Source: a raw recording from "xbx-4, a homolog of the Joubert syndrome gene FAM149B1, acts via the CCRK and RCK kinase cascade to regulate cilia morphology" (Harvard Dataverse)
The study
The authors film GFP-tagged XBX-4 in sensory cilia of live C. elegans (amphid and AWA cilia in the head, phasmid cilia in the tail), in wild type and in dyf-18 mutants (DYF-18 is the worm CCRK kinase). The recordings were collected for kymographs and particle velocity measurements. All deposited recordings are included, also those filed as not moving or discarded, so movement should not be assumed.

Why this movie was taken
It is one of several wild-type phasmid recordings. Grey is XBX-4::GFP, apparently expressed from the xbx-4 promoter (promoter and tag order inferred from the file name). Dendrites and tissue autofluorescence may also be in the field. Single plane, one channel (488 nm), 512 x 512 px, 0.133 µm per pixel; 280 frames about 0.301 s apart, 0 to 83.9 s. No stimulus is recorded; age, immobilisation and body orientation are unknown. Gamma 0.5, fixed contrast (bright spots may clip), slight smoothing, no bleach correction. The stack was probably motion-aligned, so shifting black edges and whole-image jumps or rotations can be artefacts.

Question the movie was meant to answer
Where is XBX-4::GFP in wild-type phasmid cilia, and does any of the signal move along them, in which direction and how fast?

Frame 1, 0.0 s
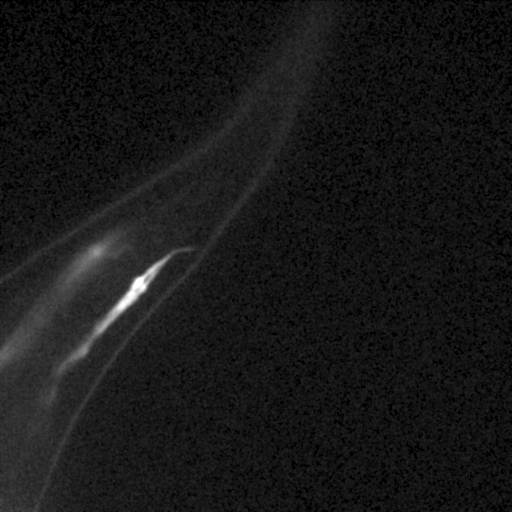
The movie films a phasmid, a chemosensory organ in the worm's tail. On each side, the PHA and PHB neurons send dendrites toward the tail tip, and each ends in a cilium that runs through a glial channel to a pore in the cuticle. In *C. elegans*, kinesin-II and OSM-3 carry intraflagellar transport (IFT) trains from base to tip at about 0.7 µm/s along the doublet-microtubule middle segment, and OSM-3 alone at about 1.2 µm/s along the distal singlets; dynein-2 returns them. The experiment asks whether XBX-4 travels this way or stays put. At 0.3 s per frame, such trains would be trackable.

At the start, XBX-4::GFP fills both dendrite endings and cilia. It is strongest in two adjacent swellings, probably the PHA and PHB ciliary bases, and in the dendrite ends just anterior to them. Two closely paired cilia extend posteriorly, then merge into a thin, dimmer process bending to the body wall, roughly 9 µm from the bases, which fits full-length phasmid cilia. The dimming suggests less XBX-4 distally, though a thinner or out-of-focus process would also look dim. The blurred strand alongside is probably the opposite phasmid. One frame cannot show transport.

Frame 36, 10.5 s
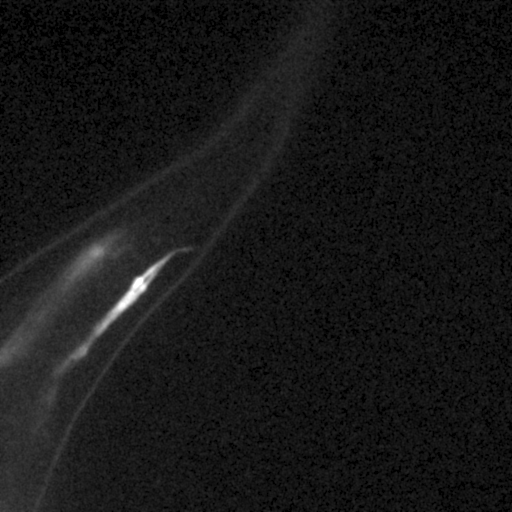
The phasmid neurons hold XBX-4 in a steady distribution over these 10 s. The two ciliary bases and the dendrite ends behind them keep the strongest signal, the paired cilia stay filled, and the thin distal process remains dimmer out to the body wall. At known IFT speeds, an anterograde train would cross a cilium this long in roughly 10 s, so trains present at the start should largely have reached the tip or turned back. The unchanged profile therefore means either that most XBX-4 is retained in place, or that entry and return are balanced; a steady pattern alone does not rule out IFT.

The smaller dendritic swelling about 12 µm anterior to the bases also stays put, so it is probably a varicosity or a held pool rather than a travelling carrier. Slight differences in graininess along the cilia cannot be followed as particles, and clipping could hide modest exchange at the bases.

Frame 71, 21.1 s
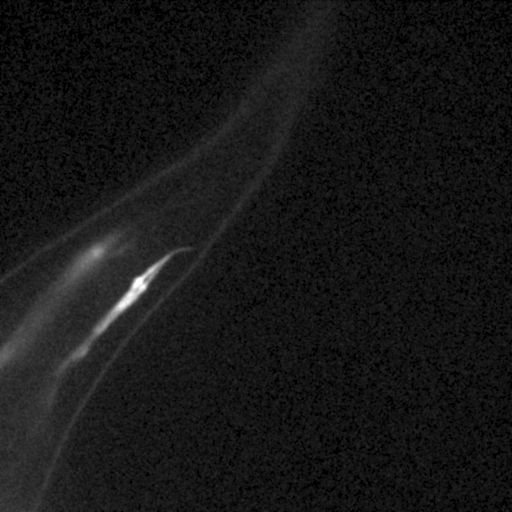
The phasmid neurons still hold XBX-4 in the same places, now for about twice the time a known anterograde IFT train would need to cross these cilia. Both ciliary bases stay brightest, the two cilia remain filled, and no patch builds up at the tip. Faint ripples of brightness in the cilia show no preferred direction over these 10 s, so XBX-4 entry and exit are either balanced or small compared with the resident pool.

The signal is fading, however. The dendrite endings and the anterior swelling have lost about 15% since the start and the bases about 10% (a minimum, since their brightest points are clipped), while the probable opposite phasmid has not dimmed. The faint outermost part of the distal process is fading too. Bleaching, with a slow focus drift toward the other phasmid, fits better than XBX-4 moving from dendrite to cilium, since the cilia dim along with the dendrites instead of gaining what they lose. Weak IFT traffic could still be hidden within this bright pool.

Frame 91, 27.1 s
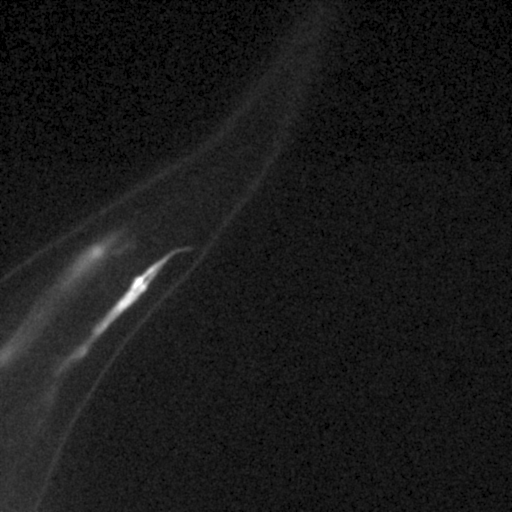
The phasmid neurons still keep most of their XBX-4 in the ciliary bases and dendrite endings, with no net shift into or out of the cilia over these 6 s. The paired cilia stay filled, and the anterior dendritic swelling keeps its position, which further supports a varicosity or held pool rather than a carrier.

The thin distal process looks slightly clearer out toward the body wall, so some XBX-4 does occupy the distal cilium. This is probably not a delivery, because its brightness rises and falls by a similar amount every few seconds and no bright patch travels out from the bases to supply it. A small focus or tissue shift fits better, and a brighter background band, which also reaches the empty field outside the worm, adds to it here.

The dendrite endings continue their slow dimming, now about 15% below the start, with the bases and cilia about 10% down. Because all three fall together, bleaching and focus drift explain this better than XBX-4 changing compartment. Weak IFT traffic could still be hidden within the resident pool.

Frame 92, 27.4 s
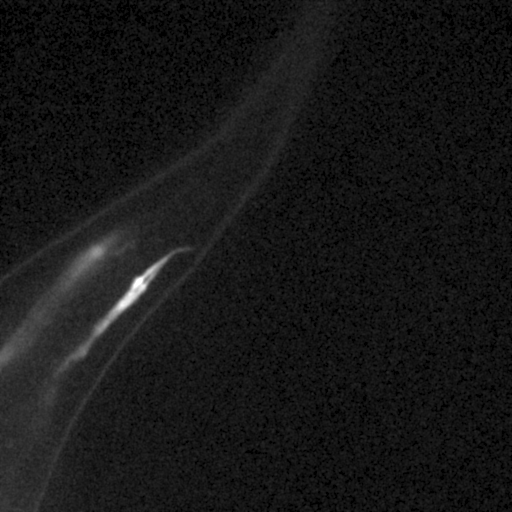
The phasmid neurons show no net redistribution of XBX-4 over this single 0.3 s step. Both ciliary bases, the paired cilia and the thin distal process keep their positions and relative strengths, and the dendritic swelling stays in place. A known IFT train would advance only about 0.2–0.4 µm in this time, roughly the resolution limit, so a still profile here neither supports nor excludes transport.

The dendrite endings look slightly more uneven, with a brighter patch just anterior to the bases. That patch was already there in the previous frame and has not shifted measurably, so it is probably resident XBX-4 seen with frame-to-frame noise, not a new arrival.

The raised background seen at 27.1 s is gone, including outside the worm, so it was a brief imaging fluctuation that says nothing about the neurons.

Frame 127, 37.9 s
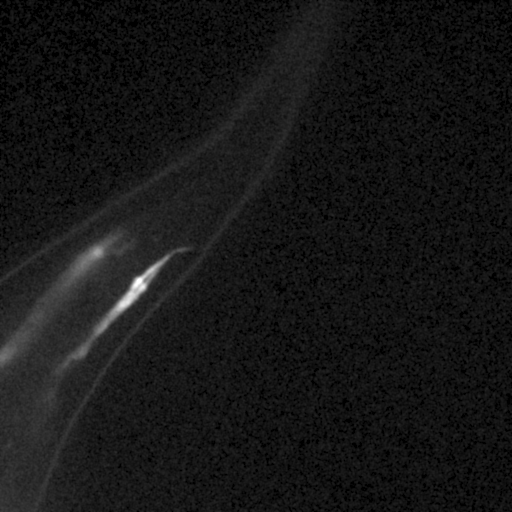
The phasmid neurons now show signs of carrying a small share of XBX-4 outward along their cilia, over a pool that otherwise stays in the same compartments. Followed from frame to frame, faint ripples of brightness, a few percent of the local signal, drift from the bases toward the bend of the paired cilia at about 0.9 µm/s; one takes about 5 s, from 28 to 33 s, to cover 4.3 µm. That is close to the 0.74 µm/s reported for an IFT protein in the middle segment and below the 1.15 µm/s of the distal segment (PMC2268012). Kinesin-driven trains are therefore the likely carriers, although no IFT marker is imaged. No matching inward movement stands out.

The resident pool dims as a whole. The dendrite endings and anterior swelling have lost about a quarter of their signal since the start and the bases about a fifth, while the probable opposite phasmid is slightly brighter. Bleaching with focus drift explains this better than delivery, because the cilia dim too. The patch just anterior to the bases blends into its surroundings as the dendrite endings fade, and the two bases look more distinct as clipping eases. The swelling itself has not moved.

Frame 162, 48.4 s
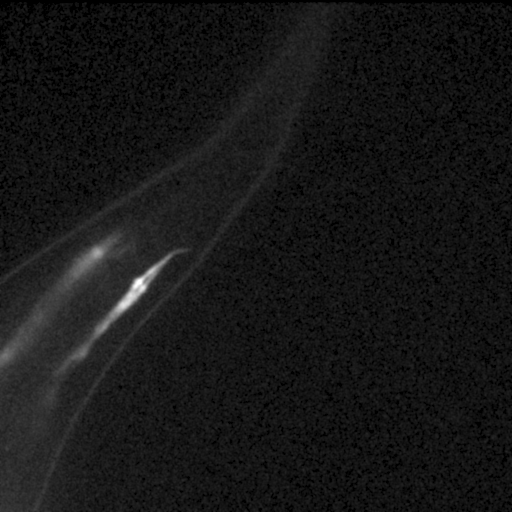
The phasmid neurons keep XBX-4 in the same compartments through 48 s, with weaker signs of outward traffic than in the previous 10 s. The ciliary bases and dendrite endings remain strongest, the paired cilia stay filled, and the dendritic swelling holds its place. Faint ripples along the cilia still favour the base-to-tip direction, at roughly 1 µm/s, and no inward stream is detected. The moving share is small, so a large resident or balanced pool remains the best reading.

The tail is nearly still. The narrow region posterior to the phasmid and the body wall keep their positions relative to the cilia to within about 0.2 µm, so muscle activity is not disturbing the neurons. The distal process appears about half a micrometre shorter than at the start. Its outermost, faintest part has been fading gradually, together with the dendrite endings (about 30% down) and the bases (over 20% down), so bleaching and defocus explain this better than ciliary shortening or XBX-4 withdrawal.

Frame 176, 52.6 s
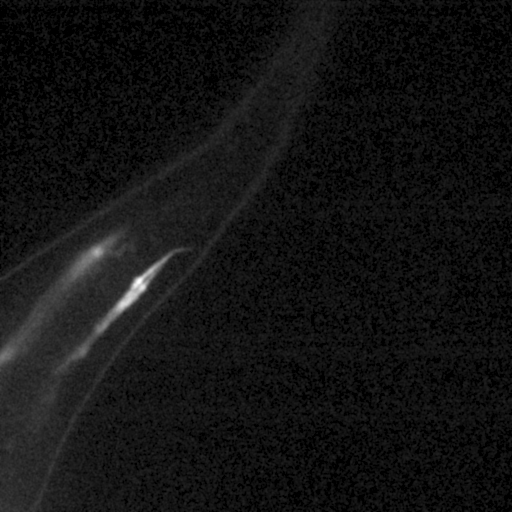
The phasmid neurons show outward XBX-4 movement in the paired cilia again during these 4 s, while the resident distribution stays as it was. Faint brightness pulses, each about 5% of the local signal, travel from near the bases toward the bend at about 0.7–0.8 µm/s; one that set out at about 46 s completes its 4.3 µm path by about 51.5 s, and a second follows about 3 s behind. That speed fits known anterograde IFT along the middle segment, so XBX-4 is probably either riding trains or bound to something that does. No comparable inward stream appears. In the thin distal process the signal is too dim to tell whether the pulses continue.

Most of the protein does not take part: the ciliary bases and dendrite endings stay strongest and the dendritic swelling keeps its place. The visible end of the distal process lies a few tenths of a micrometre further out than at 48.4 s, about the variation between neighbouring moments. The tail stays still, so worm movement does not explain the pulses.

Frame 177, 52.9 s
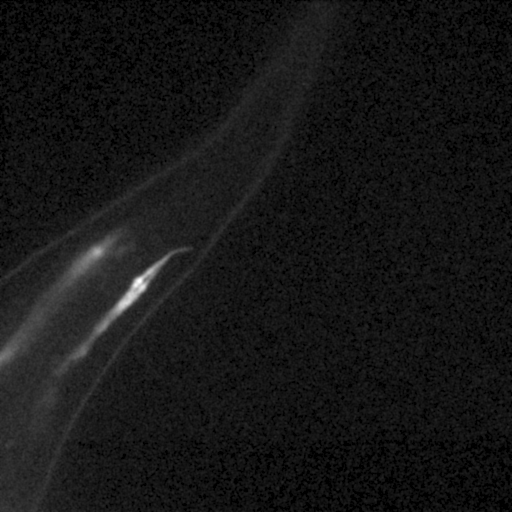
The phasmid neurons show no resolvable transport of XBX-4 over this single 0.3 s step. Both ciliary bases and the anterior dendritic swelling stay in place, and the faint pulses travelling outward just before would advance only about 0.2 µm, too little to follow between two moments.

The distal process looks clearer near the body wall, but this is unlikely to be a delivery or a movement of the cilium. The extra signal is spread along the process with no travelling patch, and the process keeps its position to within 0.05 µm. The background, inside and outside the worm, was unusually dark at 52.6 s and has largely recovered here, so part of the apparent gain is an imaging fluctuation. The gap between the two cilia is no less distinct than such single moments usually vary. Nothing here suggests bending, and these sensory cilia are not known to beat.

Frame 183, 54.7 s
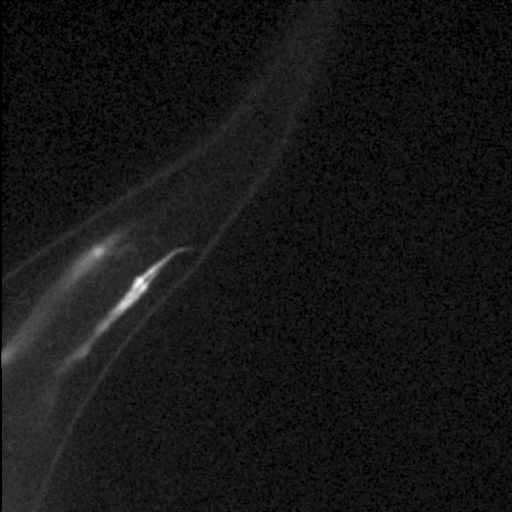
The phasmid neurons keep most XBX-4 in the same compartments over these 1.8 s, while a small outward stream continues in the paired cilia. The two ciliary bases and the dendrite ends just anterior to them stay brightest, and the anterior dendritic swelling holds its place. The faint pulse that left the base region at about 48.6 s is now nearing the bend, with a dimmer gap behind it, still at about 0.7–0.8 µm/s. In 1.8 s it advances about 1.3 µm, and it is visible only when followed over several seconds, because it adds about 5% to an already filled cilium.

The bases, cilia, swelling and opposite phasmid all shift together by about 0.1 µm at 54.7 s, which points to a whole-image alignment step rather than the tail relaxing or the cilia bending. The gap between the two cilia does not change beyond noise. The moving fraction is therefore better judged relative to the bases, where its direction is clear.

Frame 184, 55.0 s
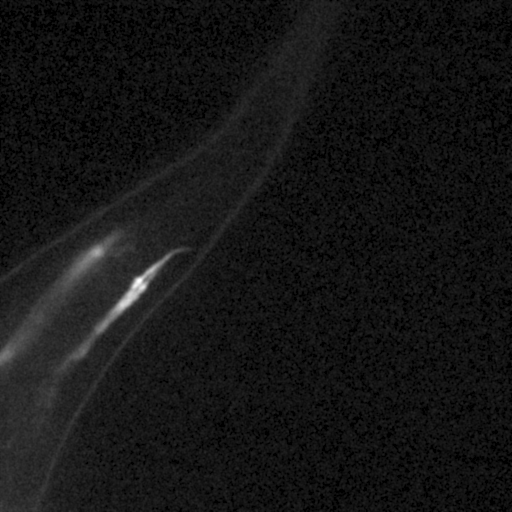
The phasmid neurons hold XBX-4 in the same compartments over this single 0.3 s step. The ciliary bases, filled cilia, distal bend, anterior dendritic swelling and opposite phasmid all shift together by about 0.1 µm, so this is probably a small residual alignment step, not a movement of one part of the worm and not retrograde transport. The narrow tail posterior to the phasmid does not move measurably against them.

The shift is about half the step expected of an IFT train, so particle motion has to be measured relative to the bases. In that frame of reference, one step is too short to show the slow outward pulses seen over the preceding seconds, and no bright patch of XBX-4 leaves the bases.

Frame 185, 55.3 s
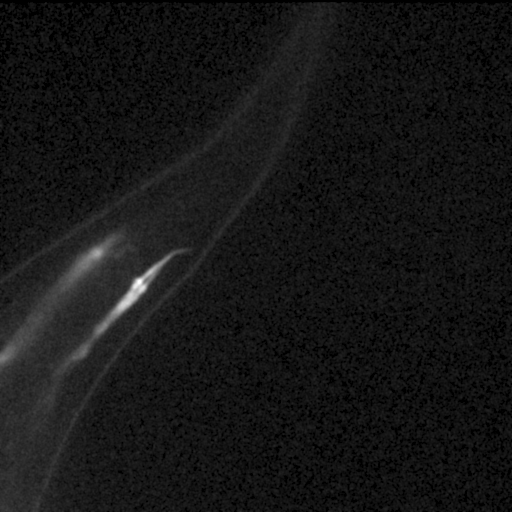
The phasmid neurons and the surrounding tail are essentially still over this 0.3 s step, and XBX-4 keeps its distribution. The narrow region posterior to the phasmid, the distal cilia and the body wall all stay within about 0.05 µm of their places relative to the bases, so there is no sign of a muscle contraction or of the tail pulling on the cilia. The whole field shifts by less than 0.1 µm, as an alignment step would produce.

The angle of the distal process and the gap between the two cilia do not change beyond what noise produces between neighbouring moments. The dendrite endings show no XBX-4 patch leaving them. One step is too short to judge transport; over the seconds around it, faint ripples continue outward along the paired cilia.

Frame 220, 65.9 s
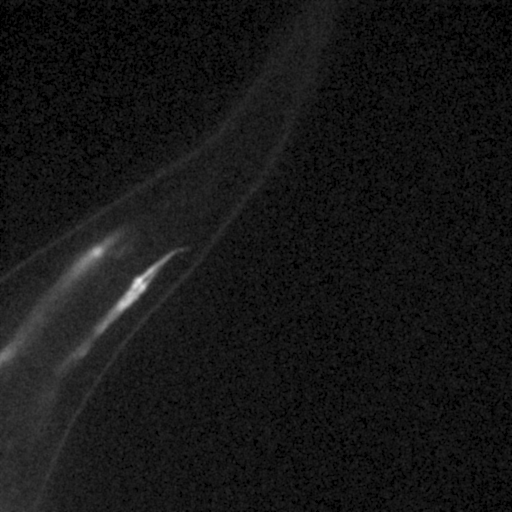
The phasmid neurons carry a clear pulse of XBX-4 outward in this interval. From about 59 to 63 s a brightening of roughly 7% moves about 4.3 µm from near the bases to the bend of the paired cilia, at about 1.1 µm/s. That lies between the 0.74 and 1.15 µm/s reported for an IFT protein in the middle and distal segments (PMC2268012), so motor-driven transport is more likely than diffusion, which would spread the signal instead of moving it. Inward movement is much less evident, and one possible inward streak near 55–60 s is too weak to establish.

The resident pool still dominates and is still fading: the bases are now down by over a third and the dendrite endings and anterior swelling by about 40%, with no matching gain elsewhere in these neurons. The probable opposite phasmid is brighter and sharper, so bleaching with focus drift is the likely cause.

The tail and distal bend stay in place to within about 0.1 µm. A faint brighter stretch lies near the distal end, but no path from the base can be followed to it, so noise or focus explains it as well as a small XBX-4 accumulation.

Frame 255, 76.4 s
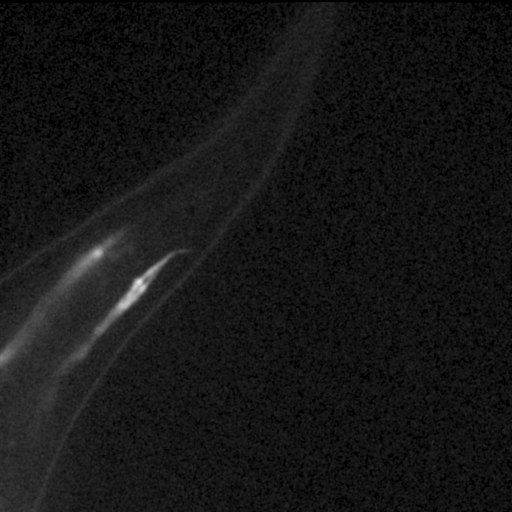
The phasmid neurons send another pulse of XBX-4 along their cilia, the strongest yet. From about 67 to 73 s a brightening of about 8% travels the 4.3 µm from near the bases to the bend at about 0.8 µm/s, close to known anterograde IFT in the middle segment. The following seconds include one weaker streak in the opposite direction, but a single streak does not establish retrograde return.

Most XBX-4 still stays put: the two bases and the dendrite ends just anterior to them remain brightest. The brightest spot in the probable opposite phasmid, perhaps its own ciliary base, also holds its place while growing brighter and sharper, as expected if the focus is drifting toward it.

The slightly brighter stretch near the distal end noted at 65.9 s has not visibly travelled, which makes a moving carrier less likely there; a small resident pool and better focus cannot be told apart. The distal cilia keep their place and angle to within measurement noise, so no bending is seen, and the gap between the two cilia is less distinct than at the start as the image softens.

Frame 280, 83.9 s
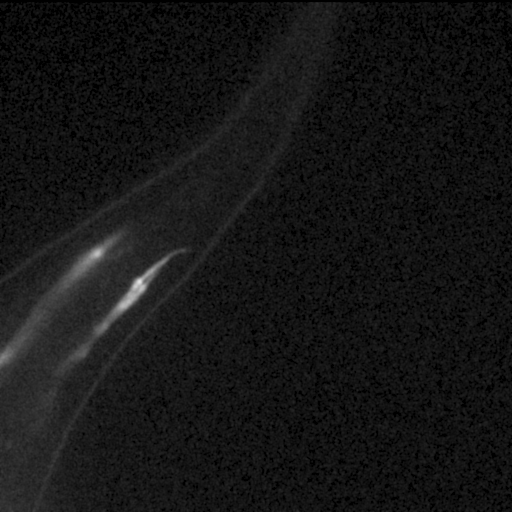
The phasmid neurons end the recording with XBX-4 in the same compartments as at the start, but with only about half the signal in the bases, dendrite endings and paired cilia. All three fell together, so this is loss of light, not transfer between them. Bleaching is probably the main cause, with focus drift adding to it: even the unlabelled tissue is about 20% dimmer, while the bright spot of the probable opposite phasmid is about a third brighter and narrower.

Over these last 7.5 s outward traffic is less clear. One pulse of about 5% moves from the bases toward the bend at about 0.7 µm/s, but the general preference for outward over inward movement is slight.

The distal cilia keep their place and angle. Their visible end is now about 1 µm closer to the bases than at the start, after a gradual retreat through the recording; fading of a very dim segment explains this better than ciliary shortening.

Overall, this wild-type phasmid holds a large XBX-4 pool that stays in place or exchanges evenly, and a small fraction that moves from base toward tip at about 0.8–0.9 µm/s, consistent with anterograde IFT. Retrograde return was not established.

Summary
The PHA and PHB neurons end in paired cilia that reach the cuticle through a glial channel. In other work, kinesin-driven IFT trains build and supply such cilia, and dynein-2 returns them.

In this phasmid, XBX-4::GFP occupied the dendrite endings, two swellings that are probably the ciliary bases, and the cilia. It dimmed toward the thin distal process. This layout persisted from 0 to 83.9 s, several times the roughly 10 s a known anterograde train would need to cross the cilium, so most XBX-4 is probably retained or exchanged at balanced rates.

Over this pool, a small share moved outward. Faint pulses of about 4–8% of the local signal travelled from near the bases to the bend of the paired cilia, most clearly between about 28 and 73 s.

The signal also faded steadily. By the end the bases, dendrite endings and paired cilia had lost about half, the unlabelled tissue about 20%, while the bright spot of the probable opposite phasmid became about a third brighter and sharper. Bleaching with slow focus drift explains this; transfer between compartments does not. The tail and cilia hardly moved: positions relative to the bases held to within about 0.2 µm.

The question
The movie answers most of it. XBX-4::GFP is strongest at the probable ciliary bases and adjoining dendrite endings, with less in the cilia and least distally. Part of that gradient may come from cilium thickness and focus, early clipping hides differences among the brightest parts, and without a base marker the exact compartment is inferred.

Some of it moves, from base toward tip, at about 0.8–0.9 µm/s in the paired part of the cilia (individual pulses about 0.7–1.1 µm/s). This is close to the 0.74 µm/s reported for the IFT protein DYF-11 in the middle segment, and slower than its 1.15 µm/s distally (PMC2268012). Two of three other wild-type phasmids also showed an outward preference, with less certain speeds (about 0.6 and 1.4 µm/s); one did not. The pulses are faint and the evidence is statistical, so I count the direction as fairly secure and the speed as approximate.

No retrograde stream was found, although simulated inward pulses of about 5% would have been detected; weaker or less regular return could be missed. The thin distal process was too dim to test for anything but strong traffic.

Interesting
1. Outward movement is seen without a matching return. XBX-4 may ride out on IFT trains and come back by diffusion, or return in pieces too small to see. Confidence is low on the return, moderate on the outward traffic. Two-colour imaging with an IFT protein, and XBX-4::GFP in kinesin mutants, would test both.

2. XBX-4 fills several micrometres of dendrite anterior to the bases, about as brightly as the dimmer base and roughly two-thirds as brightly as the brighter one once clipping eases. This could be a pool awaiting ciliary entry, a function outside the cilium, or overexpression. The pattern is clear, its meaning uncertain. Endogenous tagging with a transition-zone marker, plus FRAP of dendrite and cilium, would test it.

3. One base and the start of its cilium look brighter than their neighbours throughout. PHA and PHB may hold different amounts of XBX-4, but depth could produce the same difference. Confidence is low. Z-stacks with a cell-specific marker, across many worms, would decide.

